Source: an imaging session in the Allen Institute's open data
# Inhibitory cells in visual cortex keep signalling a still picture, down to where its stripes lie

Inhibitory neurons in the mouse's primary visual cortex are often described as broadly tuned cells that track how busy their neighbourhood is. In this mouse, at an early stage of learning a visual task, many carried something more exact. A striped picture stood still on the screen for up to a minute, and the inhibitory population kept signalling which picture it was for as long as it stayed. Some cells were strongly active for one picture and nearly silent for the same stripes with black and white swapped.

That signal had an odd weakness. The population almost never confused the two versions of the horizontal stripes, yet it sometimes took one vertical version for the other through a whole presentation. The signal also rode on a large common drive that swelled whenever the mouse moved. Inhibitory activity here reflected both what the eye was seeing and what the body was doing.

## The circuit and the experiment

Cortical inhibitory neurons release GABA and fall into several families. Parvalbumin cells restrain the cell bodies of excitatory neurons, and somatostatin cells restrain their dendrites. VIP cells mainly inhibit other inhibitory cells, and neurogliaform cells spread slow inhibition through layer 1 and below. In this 16-week-old male, a calcium indicator, jGCaMP8s, was targeted to all of these families together, so no cell can be assigned to one of them.

The account covers 449 cells, imaged about 9.5 times a second for an hour. They lay in eight planes, 47 to 326 µm deep, under a patch of cortex 400 µm across. This spans roughly layers 1 to 3. Activity is given as the percentage by which a cell's fluorescence exceeded its resting level, and differences are given in percentage points.

The mouse was head-fixed on a running disc. A stationary pattern of stripes filled the screen and occasionally turned by 90 degrees. A lick within a second of the turn earned water, and an early lick postponed the turn. In the published protocol each orientation comes in two versions with the black and white stripes exchanged (Groblewski et al., 2020), which makes four pictures. The pictures themselves were not available, so which pair is vertical and which horizontal is assumed from the usual convention. There were 259 changes, with no blank screen between pictures, and 13 came with a free drop of water. A picture typically stayed for 10 seconds, and the longest stayed for 59.

The hour fell into three periods. In the early period, the first 14 minutes, the mouse answered 14% of changes. In the working period, up to minute 42, it answered 93%, typically in 0.53 seconds. Its habit of licking on the off chance would have scored only about 41%. In the late period it answered 10% and took to running.

## A change sets off a brief burst in most cells

On average, a turn of the stripes excited 359 cells (80%) and suppressed fewer than 20. The population reached half of its peak within about a tenth of a second, well ahead of the typical lick. The burst needed no action from the mouse. On 43 changes that it ignored while sitting still, mean activity rose by 12 points, peaked at 0.35 seconds and had halved by 1.25 seconds. Fluorescence outlasts firing, and after ignored changes the firing estimated from it had halved by about 0.4 seconds.

This is the expected response. A new picture drives thalamic input and local excitatory cells at once, and both are known to recruit inhibition quickly. The less expected part is what remained afterwards.

## The picture stays in the population until it is replaced

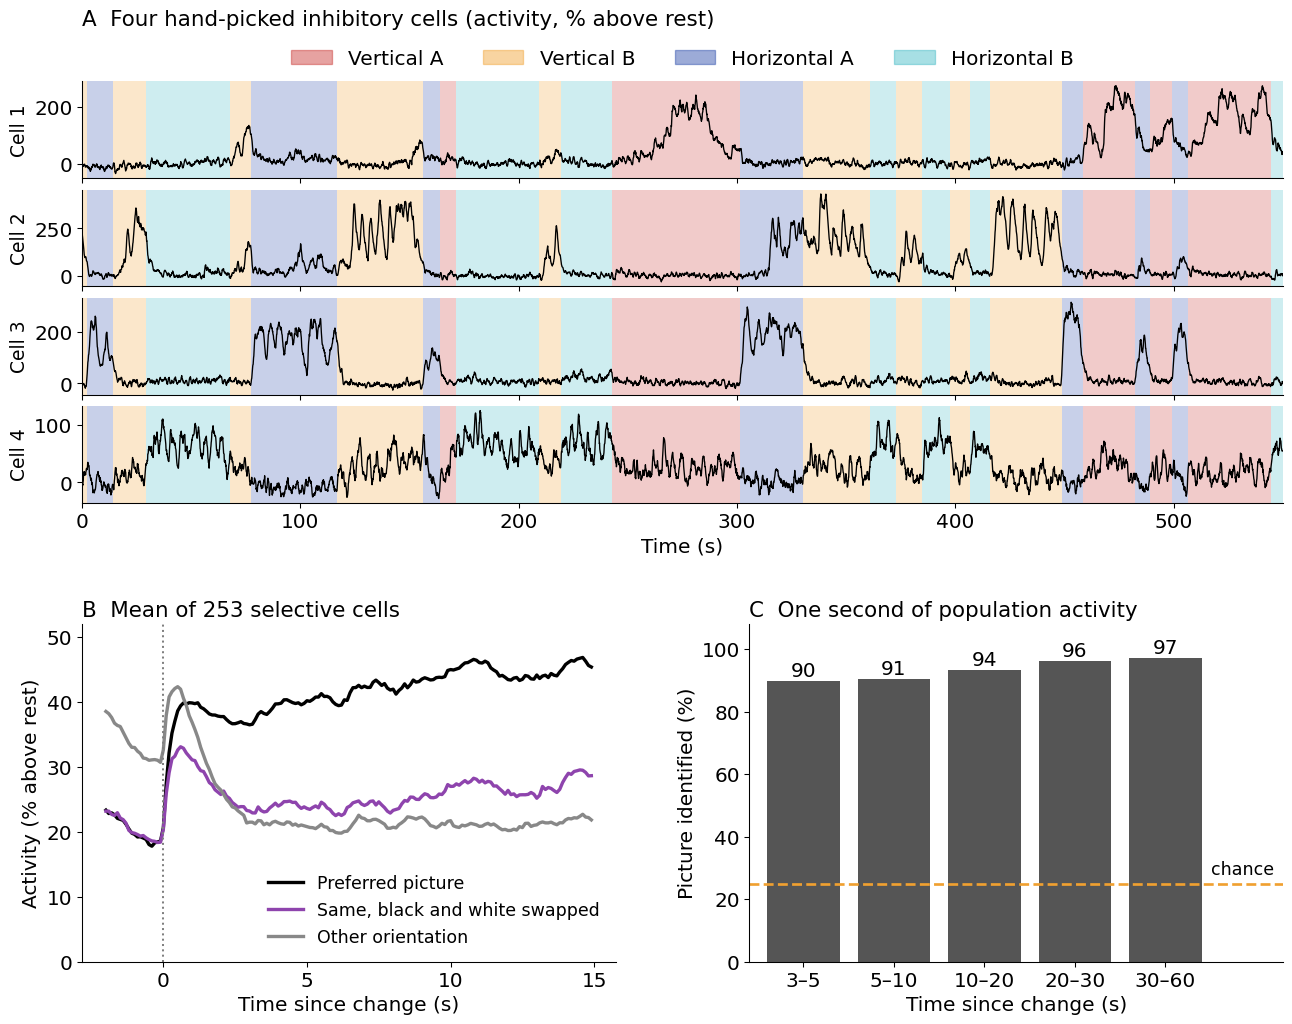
Between three and seven seconds after a change, 299 cells (67%) still distinguished among the four pictures, once movement was allowed for. Most did so modestly. In the typical selective cell, the picture accounted for 12% of the remaining variation between presentations. In 43 cells it accounted for more than a quarter, and in the best for 74%. These strongly selective cells tended to lie deep. They made up 17% of cells at 247 to 326 µm and 4% at 47 to 128 µm.

The preferences lasted. A set of 253 cells that showed a preference during short presentations kept it during 70 separate, long ones (panel B). Their activity for the preferred picture was 39% above rest at 3 to 5 seconds and 45% at 12 to 15 seconds. By then, 98% of them still ranked their best picture above their worst.

One second of population activity, taken after the burst, identified the picture 92% of the time in presentations not used to learn the patterns. Chance was 25%, and the mouse's movements alone gave 27%. After 20 seconds or more on the screen, the picture was identified 97% of the time (panel C). That rise does not mean the signal sharpened. The longest presentations came mostly from the working period, when the signal was clearest, and they were identified just as well at 3 to 5 seconds.

Some cells seem to build up over many seconds, but the evidence for a general build-up is weak. The gap between best and worst pictures widened by about a third in fluorescence, yet stayed level in the estimated firing. The firm result is that the signal showed no clear fading after the burst.

Other work has found that responses to prolonged moving stripes decline under anaesthesia but can persist in awake mice (Keller et al., 2017). Here such persistence extended to inhibitory cells viewing a motionless picture. They probably receive a continuing drive from the thalamus and from nearby excitatory cells, perhaps refreshed by small eye movements. No memory is required, since the picture was always there.

## Many cells care where the black and white stripes fall

A cell that signals only orientation should treat the two versions of a pattern alike. Yet 173 cells (39%) told them apart. At 12 to 15 seconds, selective cells averaged 45% above rest for the preferred picture, 27% for its swapped twin and 21% for the other orientation.

That average hides two groups. The third of these cells that preferred a horizontal picture fell from 45% to 12% for its twin, lower even than their 23% for vertical stripes. The two thirds that preferred a vertical picture fell only from 44% to 37%, against 21% for horizontal stripes. Cell 3 in the figure is an extreme case, strongly active for one horizontal picture and almost silent for the other.

The cells did not simply borrow this preference from the glow of surrounding fibres. That glow also distinguished the versions, but its difference was typically a seventh of that in the cell it surrounded, and most cells kept their preference when it was allowed for. Taken over the whole field, the glow identified the pictures about as well as the cell bodies did, so the information probably also runs through the mesh of inhibitory axons and dendrites. Cells with opposite preferences were intermingled, with only a faint trend across the tissue for the vertical pair and none detectable for the horizontal pair.

One possible cause is an uneven supply of light-driven and dark-driven input. A cell that pooled all its neighbours equally would largely lose track of stripe position, whereas one dominated by a few similar inputs would keep it. Such favouritism has a precedent. Parvalbumin cells most strongly inhibit the excitatory cells that strongly excite them and share their visual preferences (Znamenskiy et al., 2024). If the cells here are wired that way, each picture would sustain its own pattern of inhibition. Four pictures cannot reveal whether a given cell responds to an edge or just to a light or dark patch in the right place.

## Horizontal stripes are held firmly, vertical stripes slip

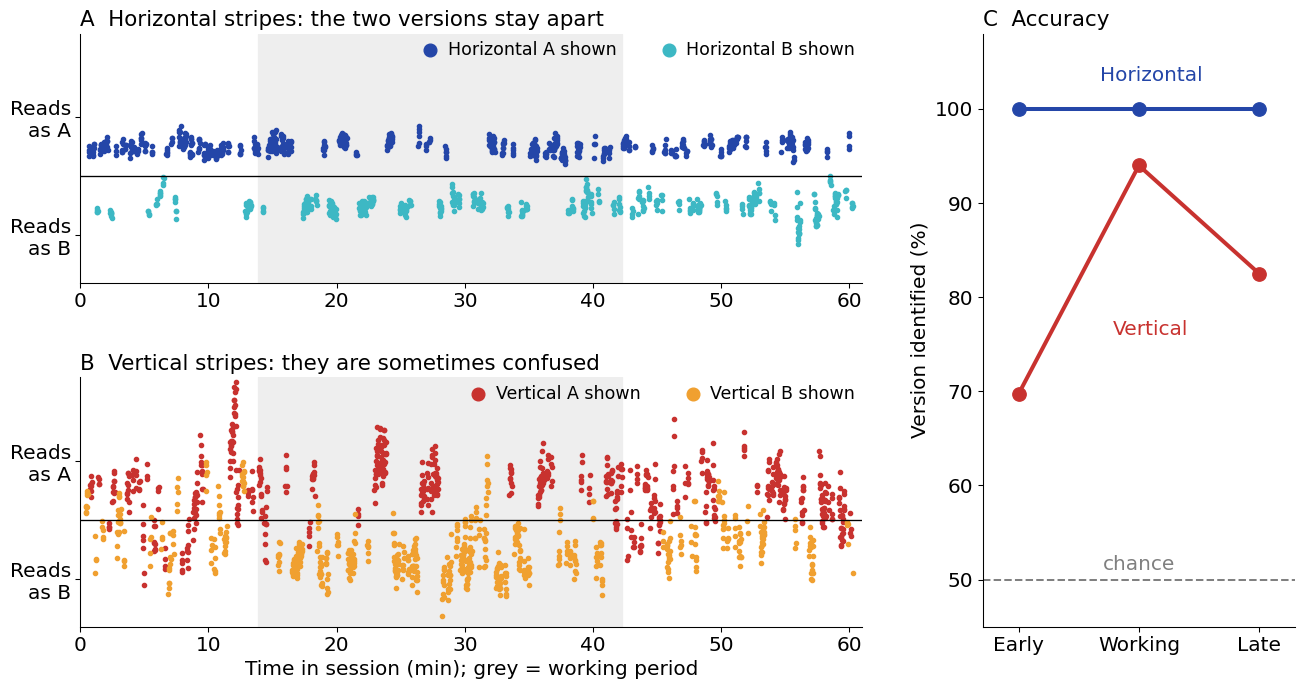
Each dot in the figure is one second of population activity. The two horizontal versions were told apart in virtually all of 1,266 seconds. The two vertical versions were confused in 14% of 1,426 seconds. Orientation itself was mistaken in well under 1% of the combined total. Single cells showed the same imbalance: about 150 distinguished the horizontal pair and fewer than 50 the vertical pair. Weak drive does not explain it, because 70% of cells were on average more active for vertical stripes.

The mistakes could last for seconds, and they were shared. In 13 of 130 vertical presentations, mostly short ones, the population signalled the wrong version for the entire time after the burst. When the cells above 200 µm had it wrong, the separate cells below had it wrong 66% of the time, against 7% otherwise. Something was misleading the whole depth of tissue together.

Preferences were otherwise fairly stable. Of 215 cells that were selective in the first half of the session, 73% had the same favourite picture in the second. Between the early and late periods, the cells' preferences correlated at 0.59 for orientation and 0.64 for the horizontal version. For the vertical version the correlation was only 0.25.

The best guess is that the eyes moved. Head-fixed mice shift their gaze mainly sideways, by roughly 10 to 20 degrees (Meyer et al., 2020). A sideways shift slides the eye along horizontal stripes and changes little. It carries the eye across vertical stripes, and a shift of one stripe width turns one version into the other. On this reading the cells were faithful to the image on the retina, and their apparent drift came from the eye.

The vertical versions were identified 70% of the time in the early period, 94% in the working period and 82.5% in the late period. That order held when every presentation counted equally, so a working mouse may hold its gaze more steadily. Eye position was not available, and the explanation is untested. One observation does not help it: reversals were about as common when the disc was still as when it moved, at 7% and 8% of two-second intervals.

## Movement lifts nearly all the cells together

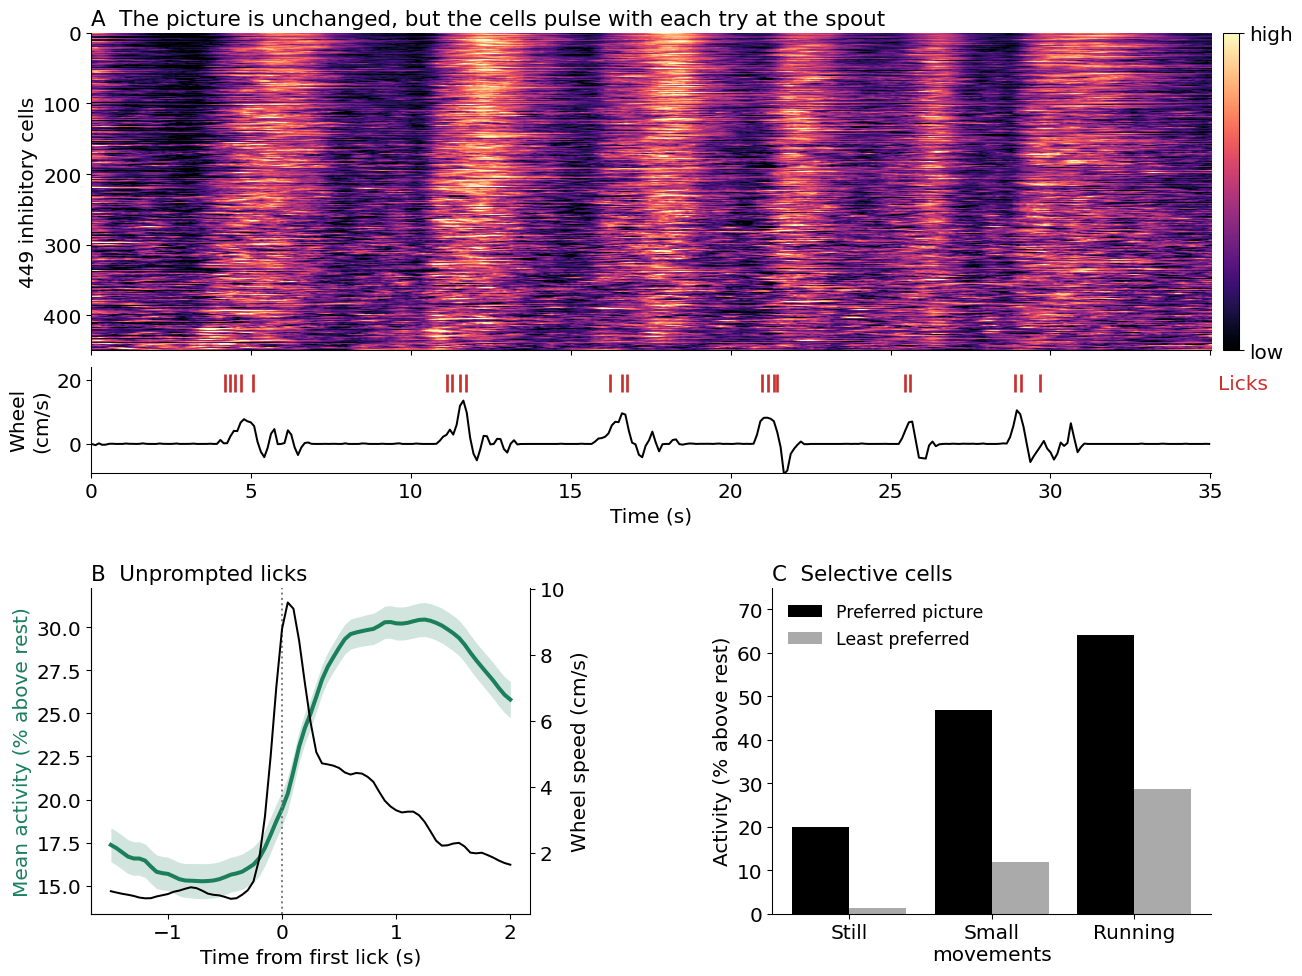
While the picture stayed the same, the cells rose and fell in concert. Pairs correlated at 0.24 on average. One common fluctuation accounted for 31% of the variation, or 29% allowing for signs of tissue motion, against 5% with the cells' timing scrambled. It moved 95% of cells in the same direction, and disc movement and licking predicted 59% of it. Pairs still correlated at 0.18 when the mouse neither licked nor moved the disc, so part of the drive is internal or reflects movements that went unrecorded.

The picture signal was also larger during movement (panel C). In the still mouse, selective cells sat 20% above rest for their best picture and 1% for their worst. During small movements, mostly tries at the spout, the values were 47% and 12%. The gap thus nearly doubled, and within the working period alone it grew by almost half. During running the values were 64% and 29%, a similar gap, but running came almost entirely in the late period, so the two kinds of movement cannot be cleanly compared. The picture signal nevertheless survived stillness, when it was identified 93% of the time.

Running raised 331 cells (74%) by more than 10 points and lowered 22 (5%) by as much. Fourteen of those 22 lay in the top three planes. They are a loose group at best, since only eight were also suppressed by small movements earlier in the hour.

Other work shows that inhibitory subtypes differ in how they follow arousal, in step with the acetylcholine receptors they express (Bugeon et al., 2022). A widespread arousal signal, acting directly and through excitatory neighbours, could produce both the common lift and the few exceptions. That mechanism is plausible but was not measured here.

## Inhibitory activity rises with a lick and gives little warning of it

During the working period the mouse tried the spout about every 3.9 seconds while it waited, typically with a small push on the disc. The inhibitory population pulsed at the same pace (panel A above). Across 200 unprompted tries, 402 cells (90%) became more active. The mean rise was 14 points, as large as the burst at a real change, although the screen had not changed and no water came. Licking also shifted the tissue, but allowing for signs of that motion left the rise intact.

Fluorescence, which had been falling since the previous try, was still level 0.3 to 0.5 seconds before the tongue touched the spout. It had gained about 2 points by 0.1 to 0.2 seconds before, just as the disc began to turn, and it peaked about a second after the lick (panel B). Estimated firing ran earlier. It had made about a seventh of its rise by 0.3 to 0.5 seconds before, with the disc still, and it peaked 0.2 seconds after the lick. Most of the signal therefore accompanied the movement. The small early part could reflect preparation or unrecorded movements, and it added almost nothing to the mouse's own rhythm in predicting the next try.

High activity before a real change went with a slower answer. The preceding second's activity correlated with reaction time at 0.33 over all 92 answers, and at 0.42 among the 80 late enough to be true reactions. The latter fell to between 0.24 and 0.36 allowing for disc movement and other factors. The most active third of trials were answered about 60 milliseconds later than the rest.

The seven misses in the working period, four of them in a row, followed activity 45% above rest, against 15% before hits. But the mouse was also moving before those misses, at 6 cm/s against 0.4, and the burst was of normal size. The simplest reading is that high inhibitory activity marks a mouse busy with something else. Nothing here shows that inhibition hid the change.

## The cells keep responding after the mouse stops answering

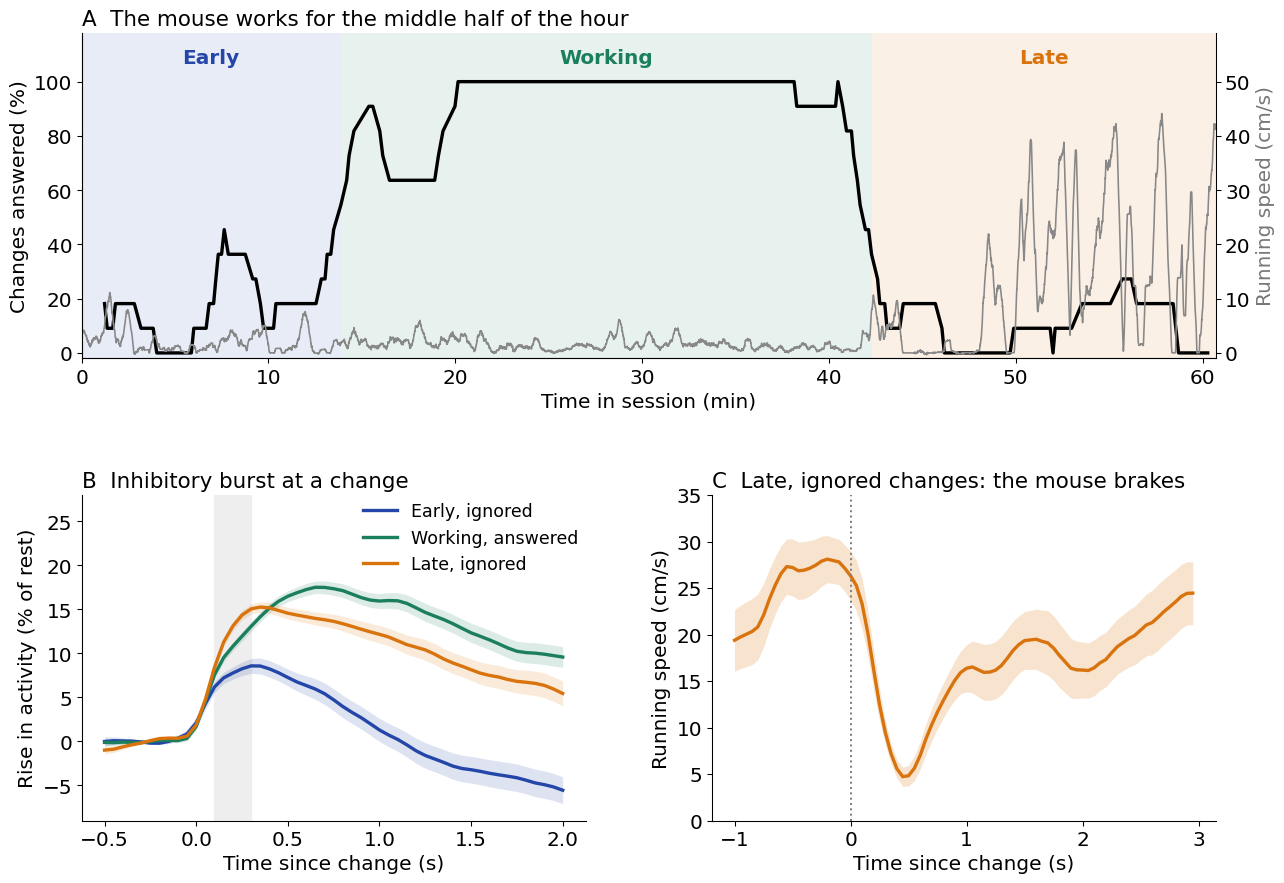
If the burst reflected commitment to the task, it should have grown when the mouse started working and shrunk when it stopped. It did grow, but it did not shrink. At 0.1 to 0.3 seconds after a change, it measured 7.5 points for early ignored changes, 10.5 for answered changes in the working period and 12.2 for late ignored ones (panel B). When the mouse was still beforehand, the values were 8.3, 10.4 and 11.0. The last two did not differ reliably, so the further late growth came mostly with running. Much the same cells carried the burst throughout, with patterns correlating at 0.85 or more between periods. Answered changes drew the largest rise only later, once the mouse was moving and drinking.

The mouse itself still noticed. On 22 late, unanswered changes that caught it running, it slowed from 27 cm/s to a low of about 5, half a second after the turn (panel C). It at least halved its speed on 16 of them (73%), against 15% of comparable moments without a change.

By then it had earned about a millilitre of water, and it left free drops untouched for more than four seconds. Satiety is a plausible reason it stopped, although it still touched the spout about 300 times, mostly while running. The visual signal was present in cortex and the change still influenced movement, so a reasonable guess is that the break lay in circuits that turn a seen event into a wish to drink. Why the burst grew after the early period is open. Rising arousal, experience within the session and slow changes in the recording could each contribute.

## What this session adds

In this mouse, upper-layer inhibitory activity had three parts: a brief and widespread burst at each change, a lasting pattern specific to the picture, and a common drive tied to movement. The lasting pattern was precise enough to register the position of the stripes, which the task never asked the mouse to report.

One hour in one animal cannot show whether training produced that precision, or what it does to excitatory cells, which were not recorded. The tissue also held bright, bushy patches that looked like glia. Cells inside them were left out, but such stray labelling means that a few of the most selective cells might not be inhibitory. The clearest prediction concerns the eyes: with gaze taken into account, the vertical stripes should be signalled as reliably as the horizontal ones.

